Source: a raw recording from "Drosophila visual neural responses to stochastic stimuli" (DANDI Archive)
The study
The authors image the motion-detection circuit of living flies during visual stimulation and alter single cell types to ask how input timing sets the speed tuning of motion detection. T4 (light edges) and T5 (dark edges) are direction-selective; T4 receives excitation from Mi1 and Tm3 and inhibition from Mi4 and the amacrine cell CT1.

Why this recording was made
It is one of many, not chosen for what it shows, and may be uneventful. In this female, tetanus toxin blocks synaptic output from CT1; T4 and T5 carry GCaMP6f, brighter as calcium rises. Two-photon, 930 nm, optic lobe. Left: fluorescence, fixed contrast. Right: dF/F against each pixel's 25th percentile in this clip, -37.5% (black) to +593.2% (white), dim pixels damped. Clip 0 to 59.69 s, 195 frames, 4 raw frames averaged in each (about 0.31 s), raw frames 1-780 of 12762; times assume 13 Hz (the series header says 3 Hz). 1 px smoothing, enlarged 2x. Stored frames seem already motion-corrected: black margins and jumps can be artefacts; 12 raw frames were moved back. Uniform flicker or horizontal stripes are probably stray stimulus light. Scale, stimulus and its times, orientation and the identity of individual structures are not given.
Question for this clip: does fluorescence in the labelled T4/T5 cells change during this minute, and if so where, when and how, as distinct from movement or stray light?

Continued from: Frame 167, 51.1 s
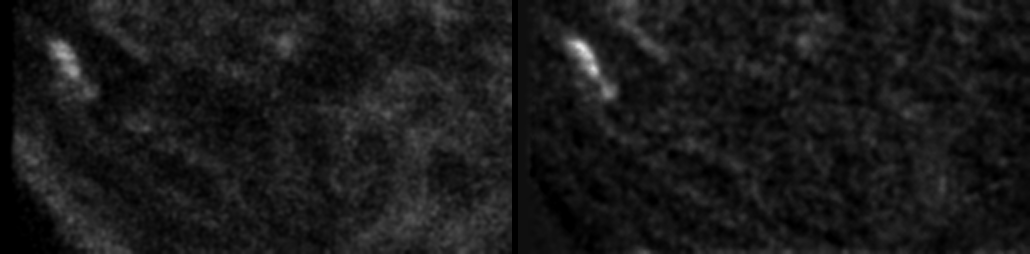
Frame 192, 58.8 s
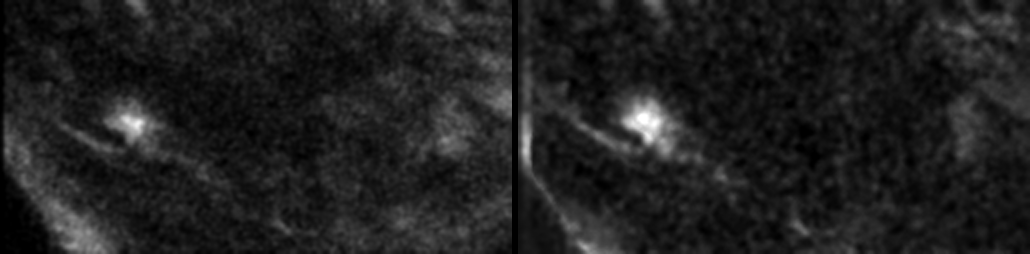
The T4/T5 processes near the side margin fire a second, shorter calcium pulse, then fall quiet before a different group rises strongly. The elongated profile decays through 52.3 s and is almost at baseline by 53.5 s. It brightens again at 54.8 s, mainly at its outer end, stays partly raised to about 56.5 s and is lost by 57.5 s. The marginal tissue changes little between 53.5 and 54.8 s, so the repeat is probably real calcium. A profile at the upper edge on the far side is also raised from about 51 to 57 s, as it was before the third response.

The marginal tissue then brightens from 56.9 s. By 58.8 s a compact cluster farther inward has jumped to several-fold above baseline within one averaged frame, where faint resting signal lay at 51.1 s, with a thin strand alongside and a modest rise on the far side.

This arrangement reproduces the start of the first response almost exactly, about 49 s later, and the marginal tissue rose beforehand then too. The same processes have probably been driven again by the same stimulus, and so close a repeat is hard to ascribe to chance movement, although the tissue is slightly displaced here. These cells remain excitable with CT1 output presumably blocked.

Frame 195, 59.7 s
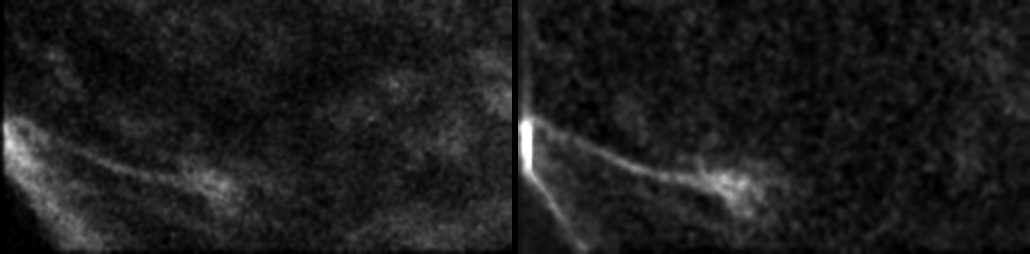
T4/T5 calcium passes from the compact cluster to processes farther inward as the clip ends. By 59.1 s the cluster has lost about half its signal in place while a beaded chain and a splayed group beyond it brighten; the cluster is almost gone by 59.4 s, but the splayed group peaks then and persists to 59.7 s, weakening and spreading slightly. The strand now runs from the side margin into that group, probably a neurite bundle entering its arbor.

Far profiles sharpen at 59.1 s and then fade, and the tissue is displaced by a few pixels beside a growing dF/F rim. Even so, cluster, chain, strand and splayed group follow one another in the same places and at the same intervals as at 9.8-10.8 s. A focus change would not be expected to repeat that sequence, so most of the handover is probably calcium, with the strand active together with its arbor. Repeated drive to successive columns by a recurring edge is the simplest reading.

Across this minute, local calcium episodes recur and end with CT1 output presumably blocked; without stimulus times or controls, CT1's effect on speed tuning cannot be judged.

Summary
T4 and T5 compute motion direction by comparing inputs with different timing. In other work, CT1 supplies local inhibition; here tetanus toxin should block its release. T4/T5 calcium rises in ordered sweeps separated by near-rest. A strong one (9.8-13 s) moves away from the main tissue margin, with several groups active together at 12.3 s. A weak one (22.5-25.5 s) takes the same direction. A strong one (32.9-35.7 s) retraces the first in reverse, and a weak one (46.2-48.6 s) also runs toward the side margin. At 58.8-59.7 s the opening of the first sweep repeats almost exactly, about 49 s later. Between sweeps a profile near the side margin stays raised at 0.6-7.4, 22.5-27 and 48-56.5 s. Edges crossing the retinotopic map in alternating directions would produce this, though the stimulus is not given.

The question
Yes. Fluorescence changes in local groups of processes, in order along the neuropil, at 9.8-16, 22.5-28, 32.9-39, 46.2-53 and from 58.8 s, with a side-margin pulse at 54.8 s. Movement does not explain it: residual shifts are mostly one to three pixels, resting texture in the far neuropil stays recognisable, and the sequence repeats and reverses through the same sites. Stray light is excluded by dark tissue between groups. Other flies of this dataset, including genetic controls, show episodes near the same times, so the responses are probably locked to a shared stimulus. Movement does spoil 49.5-50.2 s and may alter fine outlines at 34-35 s. The rim at the side edge is an artefact. The frames cannot separate T4 from T5 or reveal CT1's effect.

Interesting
1. Different strands and parts of the marginal tissue brighten in step with each strong sweep, and along the margin in opposite order in the two directions. They are probably neurite bundles and perhaps cell bodies of the active cells rather than tissue drifting into focus (fairly confident for the strands, low for cell bodies). A calcium-insensitive marker would test it.

2. Strong and weak sweeps alternate, while direction changes every second sweep. Light and dark edges driving T4 and T5 unequally in this plane could explain it (low confidence). Stimulus records and separate labelling of T4 and T5 would test it.

3. Decay varies by site. Near processes more than halve within about 0.3 s, whereas the far cluster takes a second or more to halve, both when recruited last (13-16 s) and first (to about 39 s). That points to the site rather than recruitment order (moderate confidence; cause unknown). Typical decay resembles that in the control flies, so no prolongation by CT1 block is evident here, but matched stimuli and more flies are needed.

